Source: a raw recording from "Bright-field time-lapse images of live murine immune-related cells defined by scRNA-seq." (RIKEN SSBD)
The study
The depositors filmed single live mouse cells in bright field, then isolated each with an automated cell picker and profiled it by single-cell RNA sequencing, which assigned its type. One set covers three cell lines (T cell, leukemia, hematopoietic progenitor); the other covers primary CD4+ T, CD8+ T and B cells from blood.

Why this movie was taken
It is one of many single-cell recordings linking label-free images to a sequenced cell type; it was not chosen for a particular event. This cell was typed as the hematopoietic progenitor line; the lines were imaged as a mixture (inferred from the file name). Greyscale transmitted light, Nikon Ti2-E, 20x, one focal plane; brightness is optical contrast and depends on focus, not a reporter. 30 frames, 1 min apart, 0 to 29 min. The field is a 32 x 32 µm crop, enlarged 4x to 0.08 µm per pixel, with fixed contrast and no frames dropped or averaged. The crop appears re-centred on the cell (inferred), so travel across the dish cannot be read. No treatment is recorded; medium, temperature and substrate are unknown.

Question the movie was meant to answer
No specific question is stated; what do the outline, size and internal texture of this cell do over 29 min, if anything?

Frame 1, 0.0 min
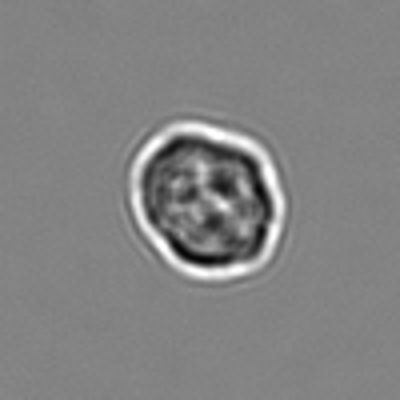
This is a single mouse blood progenitor, from a line that sequencing later identified as hematopoietic progenitor. Such cells typically grow in suspension, with a large nucleus filling most of a thin cytoplasm. Beneath the plasma membrane lies an actomyosin cortex whose tension pulls the cell toward a sphere. Where the cortex weakens or detaches, cytoplasmic pressure can push out a bleb, and where actin polymerises the edge can ruffle or extend. Without a label, the contrast comes from refractive index differences, so the movie asks what the edge, size and interior of an undisturbed cell do over half an hour.

At the start the cell is an intact short oval, about 13.5 by 12 µm including its bright rim (nearer 11.5 by 10 µm inside it), with a continuous sharp border that suggests an unbroken membrane. The outline is gently faceted, with blunt corners and flatter stretches, so cortical tension is probably uneven around the edge. No bleb, leading lamella or trailing uropod is visible, so the cell shows no clear migratory polarity. The interior is strongly mottled with dense and light patches, probably chromatin, nucleoli and organelles overlapping in one focal plane, but no nuclear boundary can be traced. Nothing here resembles a cleavage furrow or apoptotic fragmentation; cell-cycle stage cannot be judged.

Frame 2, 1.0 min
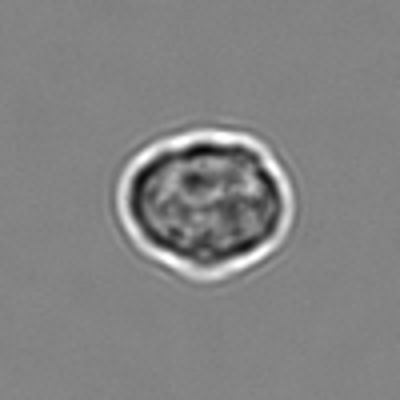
Within one minute the progenitor turns by about 55° in the plane of view, carrying its oval shape and its contents round together, with only modest reshaping of the cortex. The long axis and the pattern of dense and light patches swing by nearly the same angle, so this is mainly the cell pivoting as a body, as a loosely held suspension cell can do. The movie does not show what turned it; weak attachment, convection or the cell's own contractions could each do so.

Real reshaping is smaller. The border stays continuous, one side now comes to a blunt point between two flatter flanks, and a shallow dent interrupts the edge on the opposite side. The point is too broad and low to call a bleb, and could be a weak actin-driven protrusion or a corner between tenser stretches of cortex.

The profile is now about 14 by 12 µm, only some 6% larger in area, which could reflect slight flattening or tilt and does not show a gain in volume. The interior patches keep their arrangement but lose about a third of their contrast, most simply because they moved relative to the focal plane.

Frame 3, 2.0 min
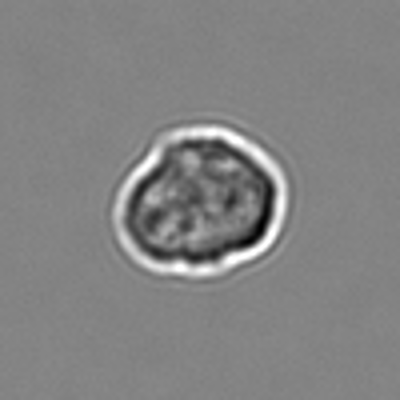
The progenitor keeps reshaping its edge without settling on a front. The blunt point seen a minute ago has sunk back into a low, slightly scalloped stretch, so it was short-lived, more like a passing bulge than the start of a stable protrusion. Roughly opposite, the outline now folds inward at a distinct notch beside a broad, low shoulder. A local band of stronger actomyosin contraction could draw the edge in there while softer cortex next to it bulges, but actin-driven ruffling would look similar at this resolution. The notch is one-sided, so it gives no evidence of a division furrow.

The profile stays about 14 by 12 µm, which argues for redistribution of the surface rather than swelling or shrinkage. Turning the old outline in the plane would not produce this one, so the cell has deformed, rolled out of plane, or both. Unlike in the first minute, the internal patches cannot be matched at any in-plane angle, which leaves rolling possible.

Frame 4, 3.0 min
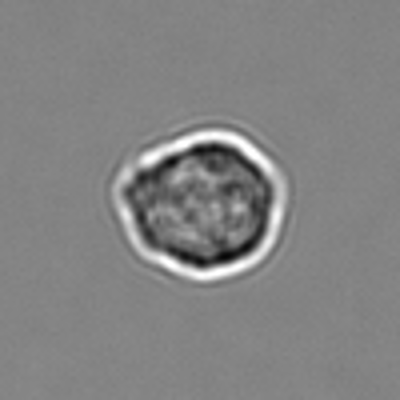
The progenitor's cortex is still remodelling, and again no deformation has lasted beyond about a minute. The inward notch has opened out into a nearly straight flank, so it was transient, which fits a brief local contraction that relaxed and further weakens any reading as a furrow. Just beside it, where the edge was smoothly rounded, the cell now draws out into a small blunt corner. The border is fainter there, suggesting a thinner or out-of-focus edge. This could be a small actin-driven protrusion or cytoplasm pushed into a softer stretch of cortex; it lacks the smooth dome of a clear bleb.

The rest of the outline has become more angular, with flat stretches meeting at low corners, while the profile stays near 14 by 12 µm. The interior looks finer and more even, and its earlier dense patches cannot be followed. Organelle movement, rolling or a small focus shift could each explain that, so it does not show a change in the nucleus.

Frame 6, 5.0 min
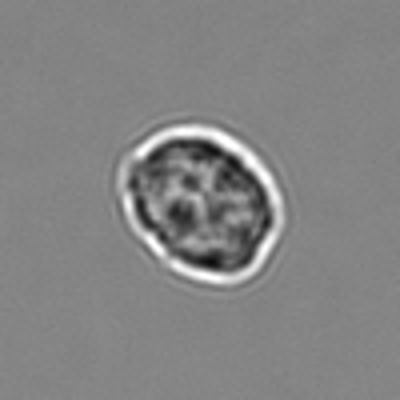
The progenitor's cortex passes through another brief indentation and then relaxes into a smoother oval, so the cell keeps deforming without committing to a front. By 4 min the blunt corner has largely been drawn back, while a shallow dent appears in another, previously convex stretch; by 5 min that dent is gone. Local actomyosin contraction followed by relaxation would fit this one-minute turnover, though rolling could also carry such features out of profile. The long axis now lies obliquely to its earlier direction, through reshaping, turning or both. The profile dips slightly at 4 min and returns to about 14 by 12 µm, giving no sign of lasting shrinkage or swelling.

A faint stretch of border persists on the side where the corner had been, perhaps a thinner or softer edge, but it never grows into a lamella or bleb. Dense interior patches stand out more strongly again, so the finer texture at 3 min was temporary; rolling or focus could explain it, and it does not indicate chromatin condensation.

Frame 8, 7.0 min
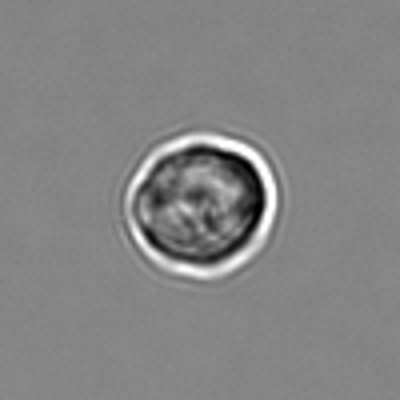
The progenitor deforms strongly, then pulls in abruptly to the most compact, roundest profile so far, ending a run of elongated shapes. At 6 min it is a lopsided wedge, about 14.5 by 12 µm, with flattened or slightly dented flanks leading to a blunt lobe. Two dense interior patches seem to keep roughly their 5 min positions, so rolling was probably small in that minute and the edge itself was reshaped, most simply by uneven cortical contraction pushing cytoplasm into the lobe. The lobe and dents are gone by 7 min, so neither a front nor a division furrow was established.

The outline is now about 12 µm across, with some 17% less area than a minute earlier, and rounder and smaller than the oval at the start. More even cortical tension could round the cell up, making it taller and narrower at constant volume; an oval cell tipping end-on would look similar. The patches match only loosely, and the dark rim is heavier on one side, which fits tilt or a focus change. The smaller profile alone does not show volume loss.

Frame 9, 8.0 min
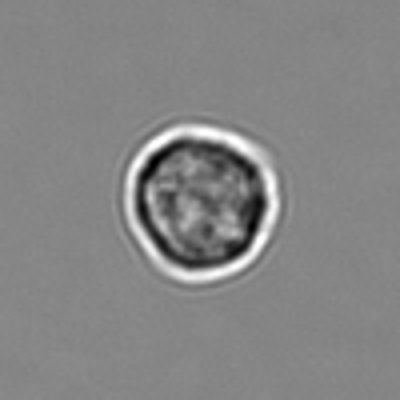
The progenitor stays round for a second minute but regains almost all of its lost profile, so the compaction at 7 min was brief and reversible. It now measures about 13 by 12.5 µm, some 13% more area than a minute ago and about the same as at the start, and it is the most nearly circular outline so far. The cortex is not yet uniform: flat stretches still meet at low corners, and one shoulder has a softer, fainter border next to a slight point. Tension is probably nearly balanced around the cell, with a few weaker patches that bulge a little; the faint shoulder could also be a thin ruffle or an edge out of focus. No bleb or leading front develops.

The dark rim, heavier on one side a minute ago, is now more even. The cell probably settled lower and wider or tipped level, or the focus shifted. The interior patches are weaker and cannot be matched, so rolling remains possible. A rebound this large within a minute argues against real volume loss at 7 min, and rounding alone, with no visible chromosomes, is not evidence of mitosis.

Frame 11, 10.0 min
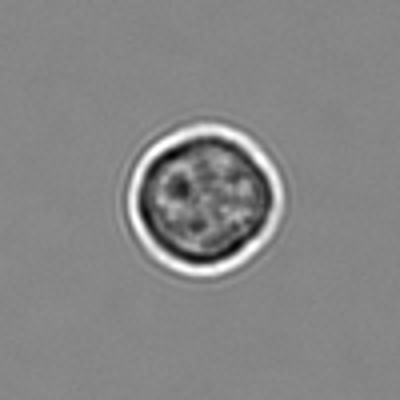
The progenitor's cortex briefly gives way and recovers. At 9 min it pushes out a broad rounded lobe and, beside it, a smaller dome set off by sharp notches, the first convincingly bleb-like shape so far. Cytoplasmic pressure probably drove membrane out where the cortex weakened or detached, while the firmer cortex between held as notches; two neighbouring contractile folds could look alike. By 10 min both bulges are gone and the profile is again about 12 µm across. In other blebbing cells a cortex reforms inside the bleb and draws it back over 1–2 min (PMC4632591), so loss by the next frame is at the fast end of that range.

The dense interior patches can be followed from 9 to 10 min, turning together by about 35° in the plane. The cell or its contents therefore rotated modestly, and a shallow dent remains about where that turn would have carried one notch. Such a turn cannot erase the bulges, so the retraction is real unless they tilted out of view. The patches could be nucleoli or organelles. Recovery of a whole, smooth outline argues against apoptotic fragmentation or division.

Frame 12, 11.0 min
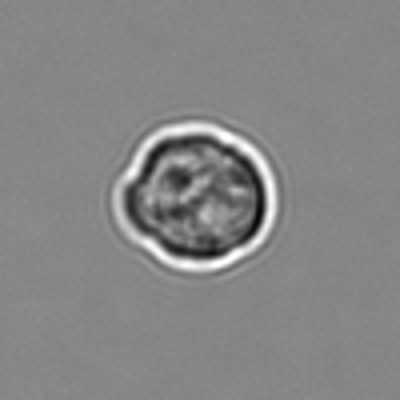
The progenitor's cortex gives way again within a minute of recovering: a broad dome about 5–6 µm across swells roughly 1 µm from a flank that was smoothly rounded at 10 min. Inward nicks mark both ends of its base, as with the dome at 9 min, so the likeliest reading is a second shallow bleb, with pressurised cytoplasm pushing out a weakened patch between firmer cortex. A blunt actin-driven lobe, or contraction at the two nicks squeezing out the membrane between them, could look much the same. The dome's fainter border may mean a thinner or out-of-focus edge.

Smaller dents mark the opposite flank, so tension is uneven around the whole cell. The profile is now about 13 by 12 µm, a local gain that does not imply swelling. The largest dense patch stays near the same flank, and the shallow dent left at 10 min roughly keeps its place. Both argue against a large roll and favour real reshaping, although the smaller patches are harder to match.

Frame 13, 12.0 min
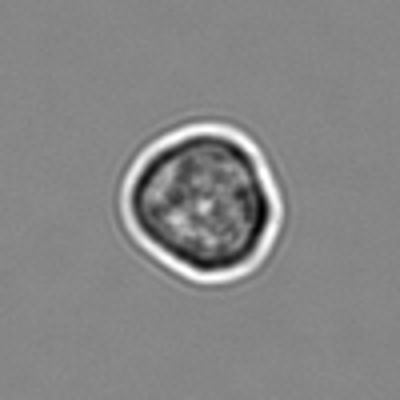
The progenitor's cortex recovers again: within a minute the broad dome has flattened into a smooth, rounded flank and both nicks at its base are gone. If it was a shallow bleb, actin and myosin probably reassembled beneath the membrane and drew it in, as suggested for the 9 min bulges. If two contractile folds had squeezed it out, their relaxation would give the same result.

Tension is still uneven, because the opposite side now comes to a low, blunt corner between flatter stretches, one slightly indented. This may be a weak protrusion or a bend between tenser pieces of cortex; it has no base nicks to suggest a bleb. The profile is about 13 by 12.5 µm, so reshaping has not brought lasting shrinkage.

The large dense patch is no longer recognisable and only smaller, fainter ones remain. Rolling or a focus change could do this, so the dome may partly have turned out of view, making this retraction less certain than the one at 10 min.

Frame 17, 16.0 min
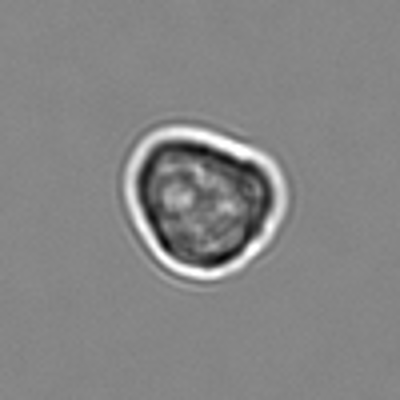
The progenitor keeps cycling between local bulging and recovery, first at a site used before and then on the other side. At 13 min a broad dome, about 6–7 µm across its base, swells between two notches, facing the same way as the 11 min dome with notches in nearly the same places. If the cell had not turned, one soft patch of cortex gave way twice; the contents are too poorly matched to be sure. By 14 min both notches have gone. Low corners and flat stretches follow, a dent appears on the opposite side at 15 min, and by 16 min a similar broad cap stands there, again bounded by two indentations.

These probably form like the earlier domes, with cytoplasm pushed into softer cortex between contracted or firmer bands. The 15 min dent hints that contraction preceded the last cap, but one frame per minute cannot prove the order. The switch of side argues against a fixed front, unless the cell rolled. From 15 to 16 min the interior cannot be matched, and a pale area at 16 min cannot be identified, so rolling remains possible. The profile stays near 12–13 µm, without lasting shrinkage, and the paired notches have not progressed as a division furrow would.

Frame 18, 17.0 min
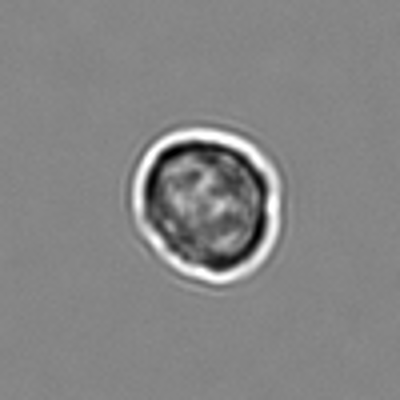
The progenitor's cortex draws the broad cap back in within a minute, and the cell returns to a smooth short oval, about 13 by 11.5 µm. Both bounding notches are gone, and a shallow dent now lies about midway along the flank where the cap stood. If the cap was a bleb, this fits actin and myosin rebuilding beneath its membrane and contracting slightly past the resting outline; one of the old notches shifting along the edge would look similar.

The interior patches keep their places with no detectable turn, although the large pale area is dimmer and less distinct. A large roll is therefore unlikely, and real retraction is better supported here than in the preceding minutes.

Tension remains uneven. The flank roughly opposite has flattened between two low corners, with a thinner dark rim that may mark a shallower or out-of-focus edge. Neither a front nor a furrow has formed.

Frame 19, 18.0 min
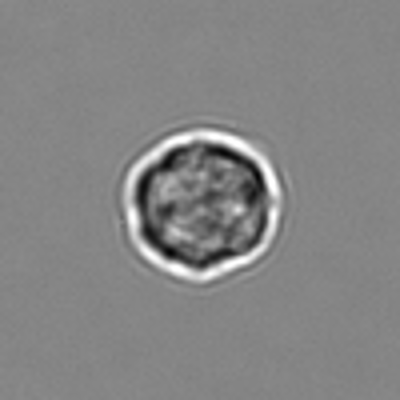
The progenitor spreads its deformation around the whole edge instead of gathering it into one dome: within a minute the short oval evens out into a rounder, low polygon, with several blunt corners joined by flat or slightly indented stretches. The flank that was flattened at 17 min has filled out, while the dent opposite has disappeared and that stretch now forms a low corner with a faint, thin border. Cortical tension probably relaxed in both places and tightened in others, letting cytoplasm shift between them. The faint corner could be a small ruffle or an out-of-focus edge.

A blunt corner near the earlier flattened flank seems to persist in slightly shifted form, now more pointed beside a shallow concavity. One minute of persistence does not establish a front, and no base nicks suggest a bleb.

The profile is about 13 by 12 µm, without clear swelling or shrinkage. The interior is finer-grained and most patches cannot be matched, so some rolling or focus change may contribute.

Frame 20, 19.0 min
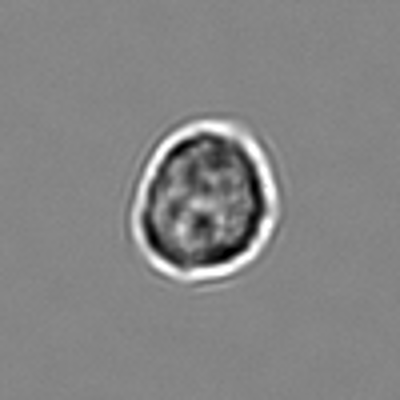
The progenitor gathers its scattered corners into one smooth egg shape: within a minute the low polygon lengthens to about 13.5 µm and narrows to about 11.5 µm. The flanks on either side of the narrower end have straightened, and the concavity beside the pointed corner has filled out, leaving that corner blunter. Stronger cortical tension along the flanks probably squeezed cytoplasm toward both ends; a cell rolling to show a longer profile would look similar. The lengthening and narrowing roughly offset each other, so they do not suggest a change in volume.

A faint-bordered corner still lies on the same flank as before, but the interior as a whole cannot be matched with the previous minute, so the movie does not separate reshaping from a roll here. A second soft-edged stretch now lies beside the narrow end, perhaps a small ruffle or an out-of-focus edge. The narrow end has no base nicks to suggest a bleb, and one frame does not establish polarity.

A dense central patch stands out more strongly, perhaps a nucleolus or organelle entering focus; it does not show chromatin condensation.

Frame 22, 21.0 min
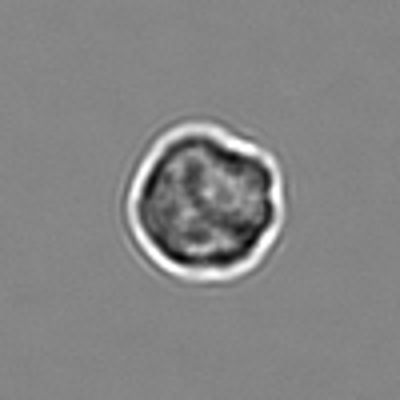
The progenitor pushes out one flank for two consecutive frames, first as a sharp corner and then as a broader lobe, while the cortex beside it draws inward. At 20 min two straight flanks meet at a point where the border fades almost completely, probably a thin, actin-driven protrusion or membrane lifting from weakened cortex, partly out of focus. By 21 min the border is continuous and the cell is still about 13 by 12 µm with its contents in place, so the fading does not suggest rupture.

The corner has become a blunt lobe about 5 µm wide, set between a fresh dent in the formerly straight flank and a small nick. Stronger contraction at the dent probably forced cytoplasm into the softer stretch; a shallow bleb would look similar. Several interior patches keep their arrangement from 20 to 21 min, so this is mainly real reshaping rather than a roll. The 19 min egg shape did not persist, and two frames do not establish a front.

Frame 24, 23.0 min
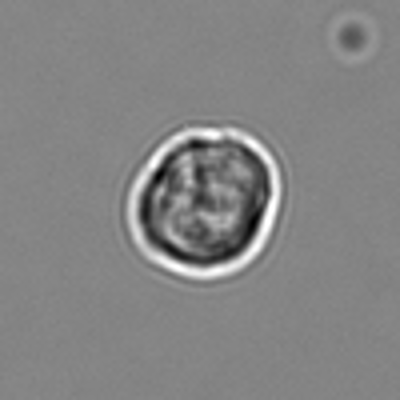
The progenitor turns by about 30° in the plane while its lobe tightens into a small dome, then loses the dome and returns to a smooth oval. From 21 to 22 min the interior patches swing together, and the broad dent beside the lobe moves round by a similar angle as it sharpens into a notch more than twice as deep. The lobe itself narrows from about 5 to 3 µm, a shallow, faint-bordered dome between that notch and a second nick, so cortex was reshaped as well as turned. Contraction probably became concentrated at the notch while softer membrane bulged next to it; a shallow bleb or a fold would look similar.

By 23 min both notches and the dome are gone, leaving a low corner above a straightened flank. The interior cannot be matched across this last minute, so the dome may have been drawn in or rolled out of view. This flank protruded for three frames, longer than most earlier bulges, yet it did not become a front, and the notch did not advance as a furrow. The profile stays near 13 by 12 µm.

The small, out-of-focus particle enters from outside the crop, so it is not a fragment seen breaking off this cell.

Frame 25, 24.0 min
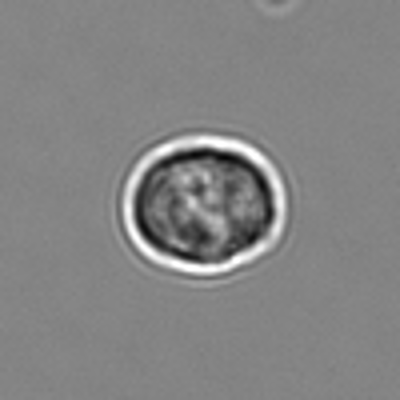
The progenitor evens out most of its edge and lengthens into a smooth oval, about 13 µm long and just over 11 µm wide including the bright border, while one small patch of cortex stays uneven. The straightened flank and the low corner above it have rounded off, and so has a faint nick at one end of the cell. A shallow dent beside a blunt, softer-edged corner now interrupts a neighbouring stretch that was convex. Tension probably rose along the two long sides and pushed cytoplasm toward the ends, with a weak local contraction making the dent.

The old corner may instead have shifted along the edge as the cell turned: an in-plane turn of about 45° would account for much of the new outline, and the interior patches cannot be matched well enough to exclude it. Reshaping, turning and rolling therefore remain open for this minute. Lengthening and narrowing roughly offset, so the cell shows no clear volume change, and the one-sided dent gives no evidence of a furrow.

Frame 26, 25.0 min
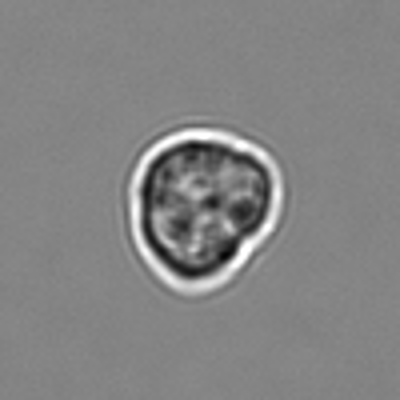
The progenitor's cortex tightens near where it was already weakly indented: the shallow dent seen at 24 min gives way within a minute to a clear notch, with a broad, rounded lobe on one side and a narrower, blunt end on the other. A stronger band of actomyosin contraction probably drew the edge in there and pushed cytoplasm into the softer cortex on either side; a fold seen in profile could look similar. The even oval is lost, and the cell now measures about 13.5 by 12 µm, with its long axis turned well away from the earlier one.

No in-plane turn of the old outline reproduces this shape, so the cell deformed or rolled out of plane. The interior cannot be matched across the minute, and new dense patches stand near the centre and in the lobe, so tilt or a focus change probably contributes. A slight nick across the lobe from the notch recalls the paired indentations at 13 and 16 min. Those did not progress, and this pair is too unequal to indicate a division furrow.

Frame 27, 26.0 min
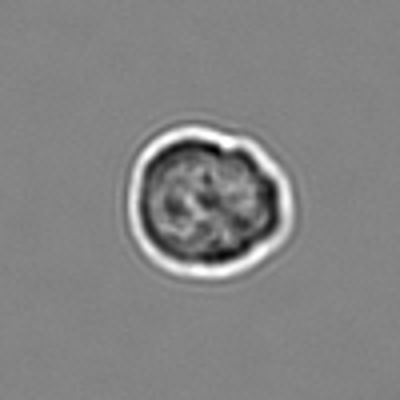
The progenitor shifts its strongest indentation to another part of the cortex. The notch that deepened at 25 min has relaxed to a shallow dent, the blunt end beside it has been drawn in, and a sharp notch now cuts the edge across the lobe, with a second, shallower dent nearby. Contraction probably eased at the first site and tightened at the others, leaving a low bulge about 3.5 µm wide between the two newer indentations and pushing cytoplasm into a broader cap beyond them. Folds or shallow blebs would look similar.

Three dense patches, one central and one on each side, keep their arrangement but turn together by about 20°. The earlier nick may therefore have moved to the second dent, leaving the sharp notch newly formed, or it may have deepened in place. That turn cannot explain the lost blunt end, so reshaping is real. The profile stays near 13.5 by 12 µm, and relaxation of the 25 min notch again argues against a furrow.

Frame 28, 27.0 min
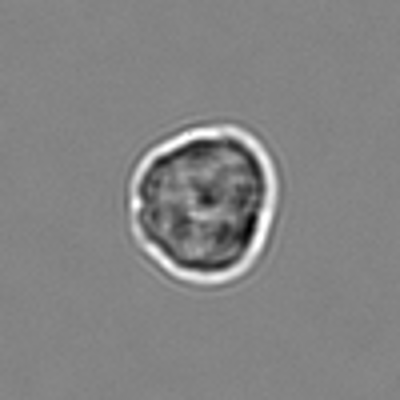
The progenitor relaxes its cortex where it was most indented and deforms a stretch that had been smooth, while its contents swing back the other way. Within a minute the sharp notch and neighbouring dent have given way to a rounded flank and at most faint kinks, and roughly opposite a broad, low lobe lies between a flattened side and a shallow concavity. A small nick divides this lobe, whose border is thinner and softer. Contraction probably eased at the old notches and tightened beside the lobe, letting cytoplasm shift into weaker cortex; small ruffles or folds would look similar.

The central dense patch keeps its place and the pattern around it turns by about 35°, opposite in sense to the preceding minute. Such back-and-forth motion suggests rocking rather than steady spinning, whether of the whole cell or of the nucleus inside it. The turn is too small to carry the old notch to the new nick, so reshaping is real. The profile is about 13 by 12 µm, some 8% smaller in area, within the range of earlier shapes and not evidence of volume loss. The notch again failed to progress as a furrow.

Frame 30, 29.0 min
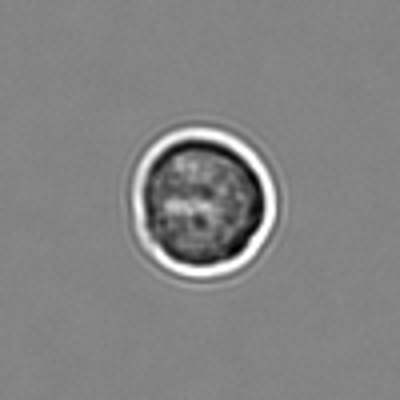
The progenitor rounds up again and ends the recording compact and intact. By 28 min the low lobe and its nick have been drawn in and the flattened flanks have filled out, probably because cortical tension became more even. One weak spot remains on the opposite side, where the border breaks at a sharp corner. As at 20 min, this may be a thin protrusion or fold out of focus. By 29 min the border is continuous and only shallow dents remain, arguing against rupture.

From 28 to 29 min the interior pattern fits best with a turn of about 50° in the plane, so the cell or its contents probably rotated once more. At about 12 by 11.5 µm the profile matches the compact state at 7 min and has some 12% less area than at the start. The heavier dark rim fits a taller, rounder cell or a focus shift; the 7 min profile rebounded within a minute, so two small frames do not show volume loss.

Over 29 min, bulges and notches mostly came and went within one to three minutes, without a lasting front, division or fragmentation. This suggests a restless but self-correcting cortex; the underlying actomyosin activity is inferred.

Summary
This mouse hematopoietic progenitor is a suspension-type cell whose shape probably reflects a balance between cortical actomyosin tension and cytoplasmic pressure. Tension rounds the cell; locally strong contraction can notch the edge, and softer cortex can bulge. Neither actin, myosin nor pressure was measured.

The cell began as an oval, about 13.5 by 12 µm including its bright rim (0 min), pivoted by about 55° in the first minute, and stayed elongated, about 14 by 12 µm, until it formed a lopsided wedge at 6 min. It was abruptly rounder and smaller at 7 min, then regained its area by 8 min. Dome-like bulges, often between paired notches, appeared at 9, 11, 13 and 16 min, and each flattened by the next frame. From 20 to 22 min one flank protruded as a corner, a lobe and then a small dome, which was gone by 23 min. Notches formed and shifted at 25–26 min, and the cell ended nearly round, about 12 by 11.5 µm (29 min). Its border recovered after local fading at 20 and 28 min, and it neither divided nor fragmented.

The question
The movie answers this partly. The outline changes nearly every minute: round profiles at 7, 8, 10 and 29 min contrast with the wedge at 6 min, the notched cap at 16 min and the lobe at 21 min. No front or furrow persists. Other progenitors filmed the same way also reshape from minute to minute, so this is not peculiar to this cell.

Projected diameters range from about 11 to 14.5 µm. Area averages about 130 µm² over 0–6 min and 123 µm² over 7–27 min, and is about 112 µm² in the last two frames. The final profile is some 12% smaller than the first. An equally small profile at 7 min rebounded within a minute, so rounding, tilt or focus can explain it; volume cannot be measured from one plane.

Internal texture changes repeatedly, and in about half the minutes its patches cannot be matched, so rolling, organelle movement and focus cannot be separated there. Where the pattern is kept, in place or after a small turn (9–11, 16–17, 20–22 and 25–27 min), the edge changes are real reshaping. Nuclear state, cell-cycle stage and travel remain unresolved.

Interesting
1. Bulges recur between paired notches and are lost within about a minute (9–10, 11–12, 13–14, 16–17 min), and those at 11 and 13 min face the same way with notches in nearly the same places. They may be shallow blebs retracted by rebuilt cortex, which in other cells takes 1–2 min (PMC4632591), or membrane between contractile folds. The recurrence is clear; the mechanism is moderately uncertain, as is whether one patch of cortex gave way twice. Imaging every few seconds with membrane, F-actin and myosin markers, with and without blebbistatin, would test this.

2. One flank protrudes for three frames (20–22 min), longer than most bulges, and its dent is carried round with the turning contents as it deepens. It could be a failed attempt at polarity or a persistently soft patch. I am fairly sure of the persistence but unsure of its meaning. Polarity markers, Arp2/3 inhibition and a chemokine gradient could separate these.

3. The contents turn in the plane in discrete steps: about 55° at 0–1 min, 35° at 9–10 min, 30° at 21–22 min, 20° at 25–26 min, then 35° back the other way at 26–27 min, and probably 50° at 28–29 min. At 0–1 min the outline turns with them, so the whole cell pivots; elsewhere the nucleus may turn within it. Confidence is high for the first three, moderate for 25–27 min and lower for the last; the cause is unknown. Three-dimensional imaging of labelled DNA and sparse surface beads would distinguish whole-cell from nuclear rotation.

